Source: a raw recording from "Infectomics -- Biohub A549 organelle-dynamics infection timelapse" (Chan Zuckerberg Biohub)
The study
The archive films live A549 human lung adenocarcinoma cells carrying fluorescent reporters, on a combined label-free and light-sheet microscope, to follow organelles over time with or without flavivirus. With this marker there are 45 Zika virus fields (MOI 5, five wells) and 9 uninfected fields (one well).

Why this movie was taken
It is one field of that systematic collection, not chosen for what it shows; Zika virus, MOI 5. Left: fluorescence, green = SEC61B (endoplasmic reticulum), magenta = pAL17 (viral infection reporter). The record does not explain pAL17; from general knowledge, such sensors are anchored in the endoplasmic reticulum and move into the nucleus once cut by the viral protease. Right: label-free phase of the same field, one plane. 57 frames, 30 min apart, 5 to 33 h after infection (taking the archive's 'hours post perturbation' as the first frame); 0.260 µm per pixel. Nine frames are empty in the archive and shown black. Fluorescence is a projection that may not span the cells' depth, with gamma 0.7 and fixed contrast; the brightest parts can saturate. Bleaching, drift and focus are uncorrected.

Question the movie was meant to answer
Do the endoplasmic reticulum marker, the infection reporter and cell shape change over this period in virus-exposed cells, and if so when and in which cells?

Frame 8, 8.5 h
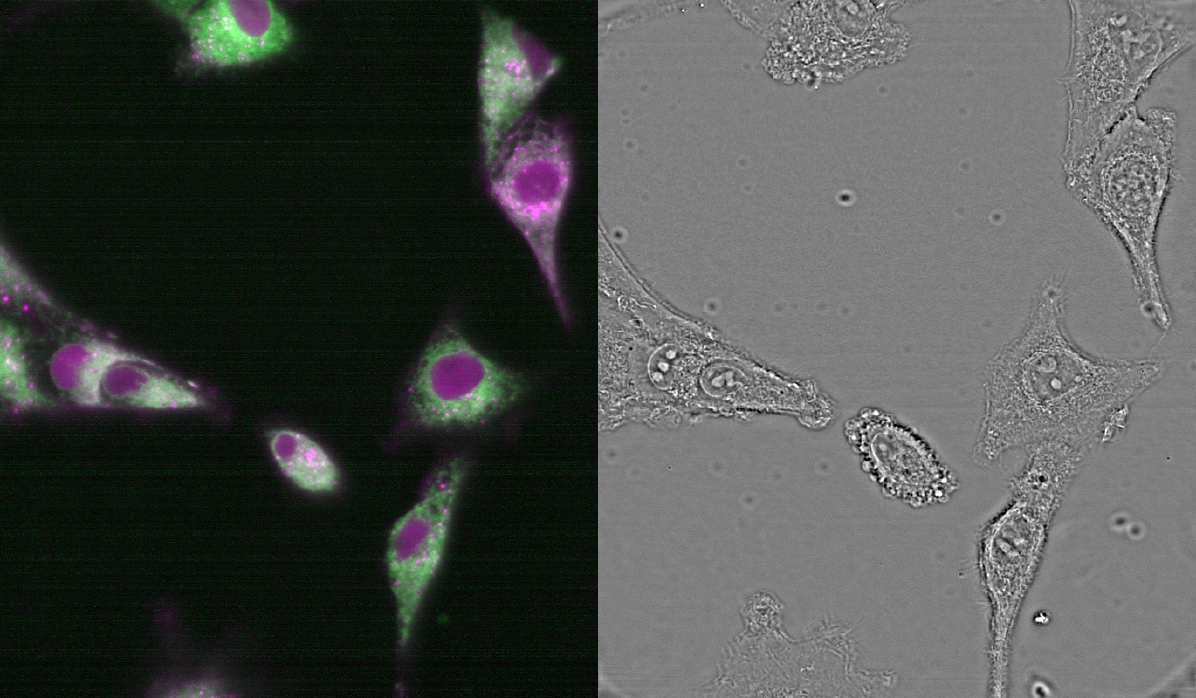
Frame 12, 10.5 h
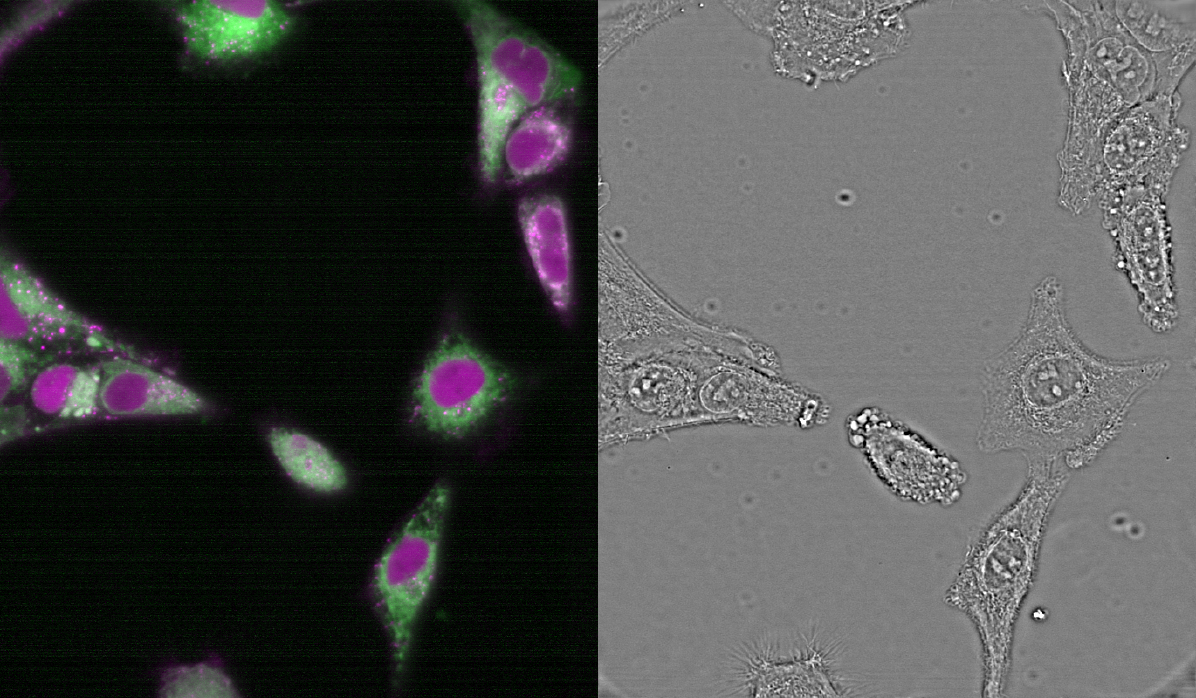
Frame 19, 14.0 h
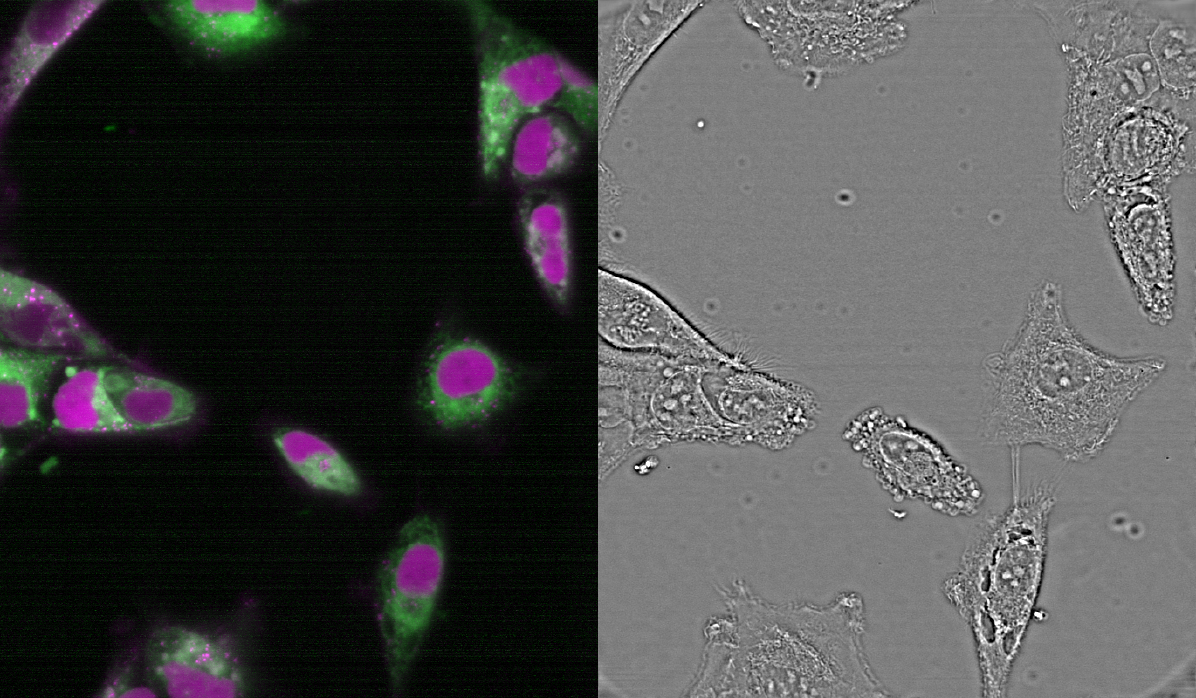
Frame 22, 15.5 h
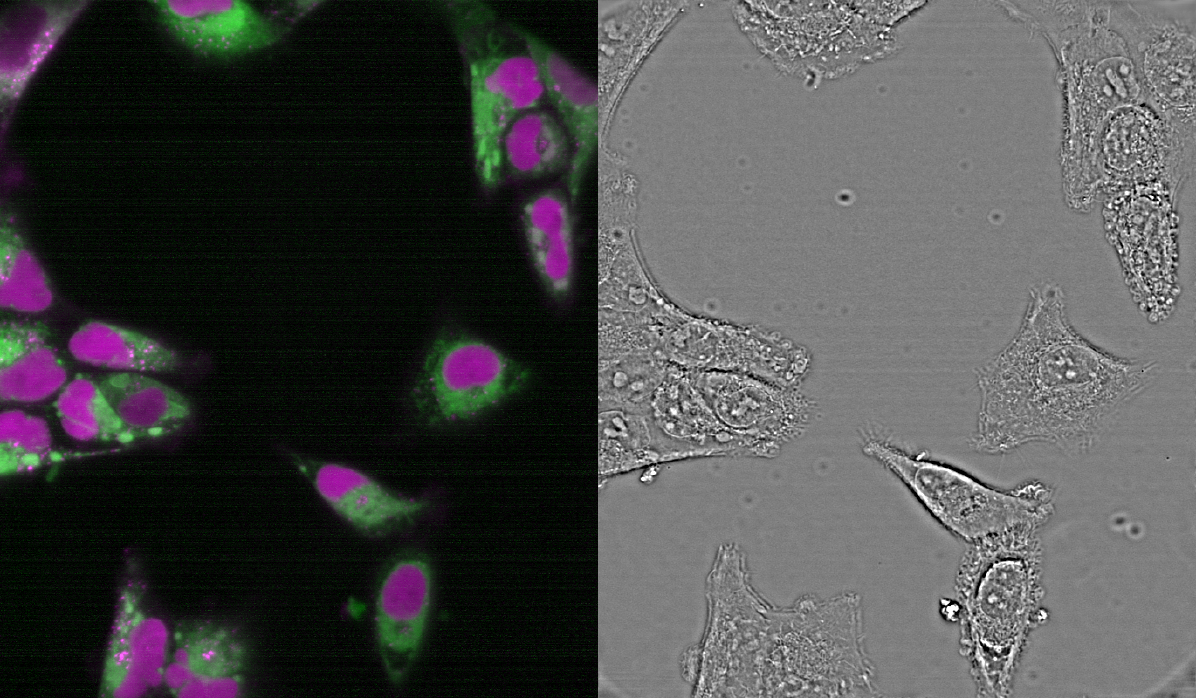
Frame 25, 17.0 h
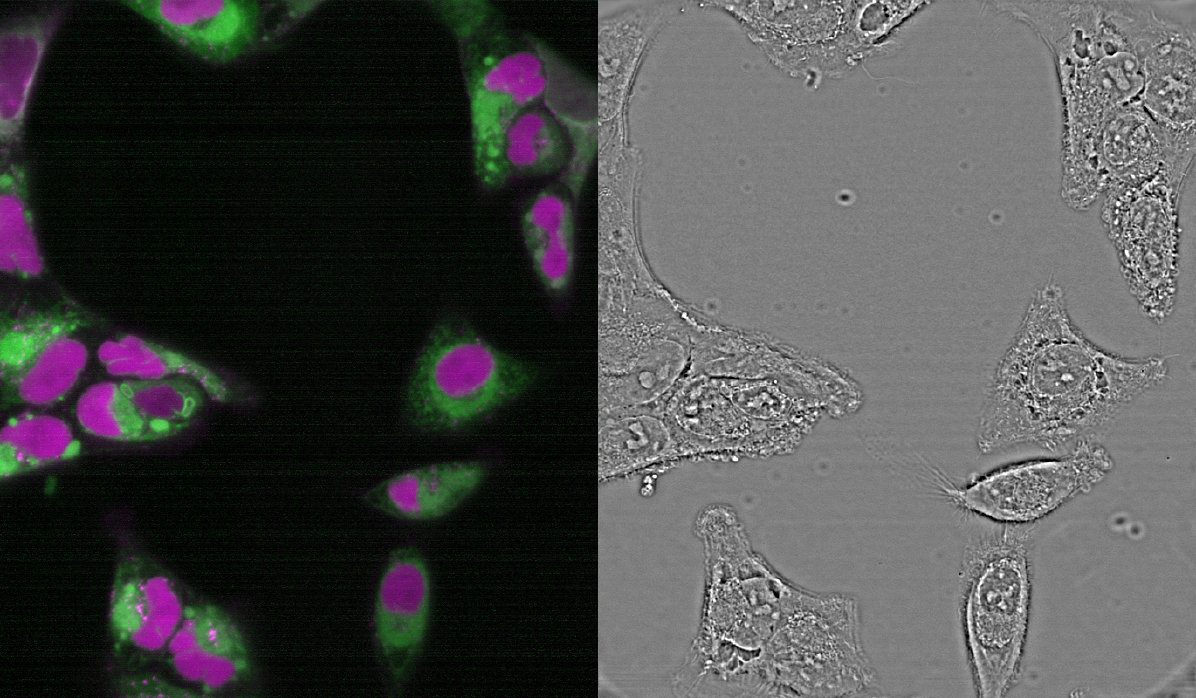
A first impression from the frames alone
A possibly enclosed cell outlives the neighbour that seemed to surround it. Seen: at 5 h the tip cell has its own pointed process. At 7.0 to 8.5 h a dark cleft curves around its nucleus. By 13 to 14 h its outline is blunt and oval. From 16 to 19 h neighbouring cells extend past it and form the cluster's leading tip. The oval outline persists beside the infection candidate's nucleus until that cell breaks up at 29.5 h. The ringed cell then appears as a narrow, intact cell with a dim nucleus and remains so to 33 h. Known: epithelial tumour cells can form cell-in-cell structures by entosis, and inner cells can sometimes escape. Inference: partial or complete enclosure would explain the oval outline, the loss of its process and the later reappearance. It also raises the question of whether an inner cell is shielded from infection, or survives its infected host's apoptosis. Simple stacking of cells is the main alternative.

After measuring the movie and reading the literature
Cell cupped by a neighbour later outlives it
In one Zika-exposed field, one lung tumour cell was cupped by a neighbour for hours, changed places with it, and was still intact when the neighbour broke up eight hours later; whether it was ever sealed inside cannot be settled from these flattened images.

The test that matters, a z-stack or membrane channel showing whether one cell is inside the other, could not be run. What follows concerns one pair of cells in one movie.

At 5 h the tip cell of the left cluster is a pointed cell on its own. Over the next hours the cell on its left presses against it: that neighbour's nucleus becomes D-shaped, its endoplasmic reticulum packs against the tip cell, and a strand runs along the tip cell's lower flank. The tip cell becomes a blunt oval. This cupping is plain in both channels.

A sealed enclosure is not shown. The neighbour's reticulum covers about 50 to 210 degrees of the circumference by eye. At 14.5 h plain medium lies within about 2 to 3 µm of the tip cell's upper reticulum edge. Evidence also runs the other way: in the other three profiled frames textured material lies beyond that edge, and an automated count found almost no azimuth with medium within 4 pixels. The fluorescence is a projection that may miss part of the depth, and phase is a single plane. Projection could make stacked cells look wrapped, and could hide a thin sheet of neighbour that lacks reticulum.

The nuclei then change places. The neighbour's nucleus is 53 pixels to the left at 19 h and 53 pixels to the right at 21 h. Afterwards the tip cell forms the rear end of the pair, next to medium. The neighbour fragments only at 29.0 to 29.5 h, so the tip cell did not emerge from a dying host.

Shielding is unsupported but not excluded. The nuclear to cytoplasmic reporter ratio rose from 0.7 to above 1.4 by 12 to 13 h during cupping, yet the nuclear signal peaked lower (0.364 against 0.63) and one to two hours later than in the neighbour. Lower reporter expression or later infection would give the same, and the uninfected ratio was not measured. Two other survivors dimmed similarly, to 0.12, though one of them is also nestled between neighbours. Survival was followed for only 3.5 h.

Temporary partial wrapping and sliding is my best reading (about 65%), with stacking (18%) and entosis with exit (15%) still open. Entosis reviews already describe deformed outer nuclei, long residence and release, and partial structures are published. The record reports nothing of this. None of four other movies, only sampled, gave a verified case. What is left as new is one ambiguous example in a Zika-exposed field.

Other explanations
1. Side-by-side or over/under stacking without wrapping: about 18%. For: crowded tip, a projection can overlay ER of cells at different heights. Against: indented neighbour nucleus and ER following the flank.
2. Complete cell-in-cell (entosis) with exit at 19-21 h: about 15%. For: crescent-like nucleus, oval inner outline, texture beyond the ER edge in three of four frames. Against: no complete ER rim, no vacuole seen all round, close medium in frame 20.
3. Tracking, splice, drift or focus error: about 2%. Ringed ER structures at the nuclear poles are followed through the exchange; fluorescence and phase agree.
Survival needs no protective cause: one pair, followed 3.5 h after the neighbour's death, with other cells also alive at 33 h.

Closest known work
Nearest opened: PMC9102690 (passages by keyword), entosis review: deformed host nucleus, inner cells viable 12 h or longer, 12-18% released in MCF7/MCF10A cultures. Same: rounded cell, deformed neighbour nucleus, hours of residence, intact separation. Differs: complete enclosure, no virus.
PMC10907354 (passages): entosis review; crescent outer nucleus and large vacuole as criteria, same release figures; no complete vacuole was seen here.
PMC5505699 (passages): mitotic entosis; partial and complete cell-in-cell structures in MCF7; the tip cell here was not seen to divide.
PMC9640912 (abstract only): live ER reporter during dengue infection; concerns ER, not enclosure.
Left as new: only one example in a Zika-exposed A549 field. Searches for Zika or A549 with entosis, and virus with cell-in-cell, gave no direct match, which does not prove absence.

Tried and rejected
The automated azimuth count was not used as a coverage measure: its texture window widens gaps and its fixed threshold misses thin ER (host ER 0.01-0.28 in frames 10-23). Its low free-edge fraction nevertheless counts against an open cell. Radial profiles replaced it, but show clear medium in only one of four printed frames. Cytoplasm masks for reporter ratios can include neighbour ER, so early single values, including the 0.94 at 11 h, are approximate. Nuclear points were hand-placed; those of checks were checked on an overlay, those of the right-edge cells were not. Not run: event counts in other movies, uninfected reporter ratio over time, volume or membrane analysis.

